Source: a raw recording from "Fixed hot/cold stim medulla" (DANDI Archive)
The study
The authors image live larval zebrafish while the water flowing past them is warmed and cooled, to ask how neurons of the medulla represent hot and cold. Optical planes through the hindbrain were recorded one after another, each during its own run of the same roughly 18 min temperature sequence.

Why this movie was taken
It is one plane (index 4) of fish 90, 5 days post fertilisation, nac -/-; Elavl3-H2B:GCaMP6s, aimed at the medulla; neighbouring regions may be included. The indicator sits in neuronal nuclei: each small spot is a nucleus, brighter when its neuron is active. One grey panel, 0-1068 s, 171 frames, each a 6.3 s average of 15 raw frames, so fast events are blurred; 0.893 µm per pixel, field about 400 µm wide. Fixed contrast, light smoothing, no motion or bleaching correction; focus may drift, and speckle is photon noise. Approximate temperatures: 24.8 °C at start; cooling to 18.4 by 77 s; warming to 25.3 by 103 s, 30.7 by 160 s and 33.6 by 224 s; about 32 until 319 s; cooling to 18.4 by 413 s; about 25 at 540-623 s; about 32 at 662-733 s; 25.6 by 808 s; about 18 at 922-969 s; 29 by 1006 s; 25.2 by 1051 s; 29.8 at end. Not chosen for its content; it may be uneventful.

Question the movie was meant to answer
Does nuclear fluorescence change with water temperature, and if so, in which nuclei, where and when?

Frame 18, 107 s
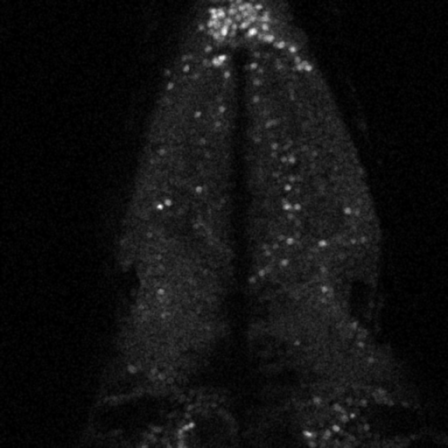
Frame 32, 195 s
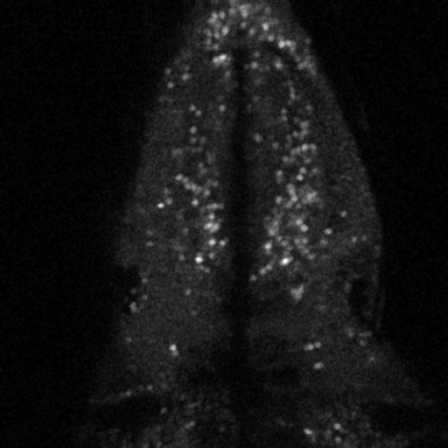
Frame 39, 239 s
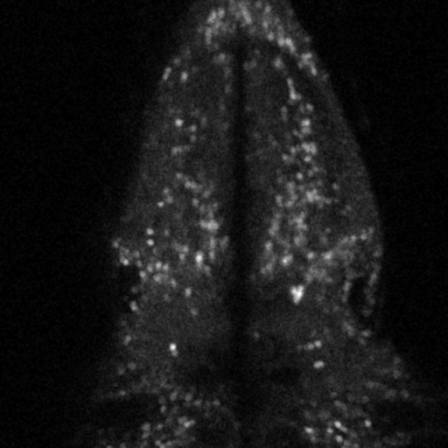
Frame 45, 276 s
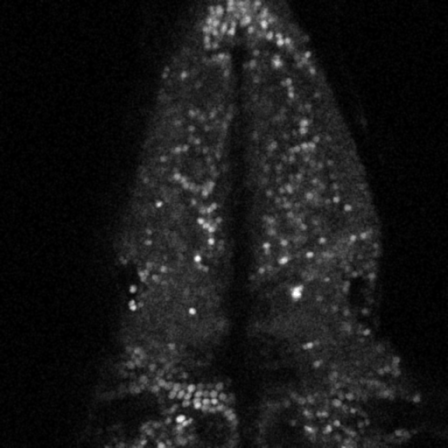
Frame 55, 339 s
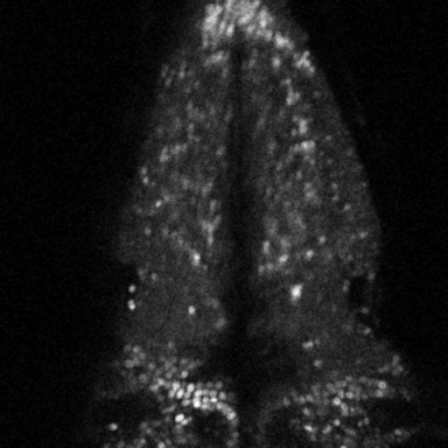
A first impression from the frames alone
A mirror-image pair of medullary nuclei lights with warming while the string beside it stays in view. Seen: the nucleus beside the string brightens at about 94-119 s during and just after rewarming from 18 to 25 °C, and is dark by 132 s. It is strong at 151-195 s, 641-666 s and 1018-1030 s, dark at 1043-1055 s and lit again at 1062-1068 s. The string two or three nuclei away is visible in most of these frames, and the mirror-image nucleus does much the same in the two later heatings. Inference: the brief signal after 18 to 25 °C, followed by a sustained one in real heat, suggests a mixed code with a transient response to warming plus a sustained response to heat, rather than pure temperature. Against this, it is weakly lit at 609 s in steady 25 °C water, and a nucleus at its place is lit in prolonged cold.

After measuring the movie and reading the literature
A heat-active brain cell with irregular extra flashes
One brain cell in a larval zebrafish lit up in all three periods of hot water and a cell near its mirror position followed later, but focus shifts during fast rewarming mean this movie cannot show that it also senses warming.

The main limit first: whether this nucleus answers warming cannot be decided here. Water was rewarmed from 18 °C three times. In the second and third, the string beside the nucleus fades and the texture of dim nuclei around it matches the lit frames poorly (0.49-0.63), so its darkening there proves nothing. Only the first ramp is usable, and its peak at 94-101 s also matches the later dark frames less well (0.66).

What is seen is solid in parts. The nucleus at the outer end of the oblique string lights in three of three hot periods, strongly in two, against a noise SD of 0.005. At 609 and 1018 s it switches on while string and surroundings stay unchanged (local texture 0.84 and 0.81 between lit and dark frames). That is hard to explain by focus, so it is most likely activity.

The two-part code is neither shown nor excluded. For it: in the first 210 s, and after leaving out badly matched stretches, adding warming rate improves the fit over heat alone (0.733 to 0.787). But the stretches were chosen afterwards and one event drives the gain. Against it: over the whole movie there is no gain (p 0.73); the nucleus is lit at 609-622 s in steady 25 °C water; it is dark at 1011 s, with the string in view, after the fastest ramp to 29 °C. The well-focused part of the first event follows the end of the ramp and is no larger than the 609 s flicker.

The mirror partner is real but different. It is the best-correlated of 201 left nuclei (r 0.76) and near the mirror position, yet misses the early and 609 s events, rises 25 s later in two of two large heatings and is weak in the third. This is one pair in one fish; mirror pairing among heat nuclei is at most mildly above chance.

No other movie gave a clear repeat (0 of 3). Fish 94 has suggestive nuclei (7 of 59 heat nuclei), but focus changed there at the same moment.

Best reading, about 45%: a heat-preferring neuron with irregular extra episodes. Their cause is untested, as is whether the cold-period signal 1.5-2 px away is the same cell. Averaging cannot make these flashes; an uncorrected single plane can make some. The nearest paper opened is PMC8374708, where heating responses depend on adaptation temperature; the record gives no results. Matched, repeated rewarmings in a volume, with a structural marker and tail recording, would decide it.

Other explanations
1) Mixed warming-plus-heat code (first reader), about 20%: for, the first rewarming, rises within the ramps at 135-160, 623-662 and 1051-1068 s, and the subset regressions; against, lit in steady 25 °C at 609-622 s, dark at 1011 s at the end of the fastest ramp, no gain over the whole movie. The rises above 26 °C are equally explained by heat alone.
2) Focus: about 20% that axial movement made most of the 94-101 s peak; for, string dims as N rises and texture is 0.66 against 132-138 s; against, N is still lit at 113-119 s in a matched plane. Focus is improbable for 609 and 1018 s.
3) Thermal-history dependence, about 10%: for, a late weak third heating and fish 94 nuclei; against, the apparent failures in the second and third rewarmings are not valid negatives, and trials are not matched.
4) Motor- or arousal-linked activity, about 5%, untestable without tail data. At 609-622 s N was the only one of 408 nuclei above the change threshold.
Mixing of two cells may add to any of these: the spot elongates in heat and its upper part has its own time course.

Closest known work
PMC8374708 (passages opened): the nearest. Mouse lamina I projection neurons in vivo; cooling responses decline in stable cold and heating responses depend on adaptation temperature. Same: central temperature neurons whose response is not plain temperature. Differs: mouse spinal cord, many controlled ramps, populations.
PMC10624821 (passages opened): fly thermosensory neurons with ON transients to heating or cooling, some with steady firing modulated by temperature. Same: the transient-plus-sustained idea. Differs: insect, repeated fast steps; here not established.
PMC5025543 (passages opened): behaviour and cortisol under heat and cold in larval zebrafish; no neurons.
Two guessed identifiers could not be opened. Brain-wide heat coding in larval zebrafish is recalled from memory only. What is left as new is one heat-active medullary nucleus and one slower near-mirror nucleus in one fish.

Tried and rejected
My first draft took the second and third rewarmings from 18 °C as failures of the warming code. Checked against local texture and frames, they are not valid negatives; that argument is withdrawn.
Warming-rate regression: result depends on the stretch used. For M the warming coefficient is negative in every fit, though not significant within 0-210 s.
Mirror rule: 18-25% of 28 right heat nuclei have a left heat partner within 6 px, against 0-18% after shifts; few cells, suggestive only.
Depth proxies from holes, edges and width gave no clean focus coordinate.
String as reference: s1 and s3 respond in cold, s2 dips on rewarming, so a nucleus-to-string ratio misleads.
Motif count: main movie 2 of 67 heat nuclei at first rewarming against 0,0,0,0,3 in control windows; fish 94 7 of 59 against 0,0,1,0,4, with whole-field texture there falling to 0.51.
Same-cell test in prolonged cold: 1.5-2 px offset, local distortion comparable.
Processing: no identical consecutive frames in the three other movies (not run on the main one), at most 0.22% saturated pixels in the frames sampled. The 6.3 s averaging can blur onsets but cannot create episodes of 2-5 frames; a single plane without motion correction can turn axial movement into apparent flashes.

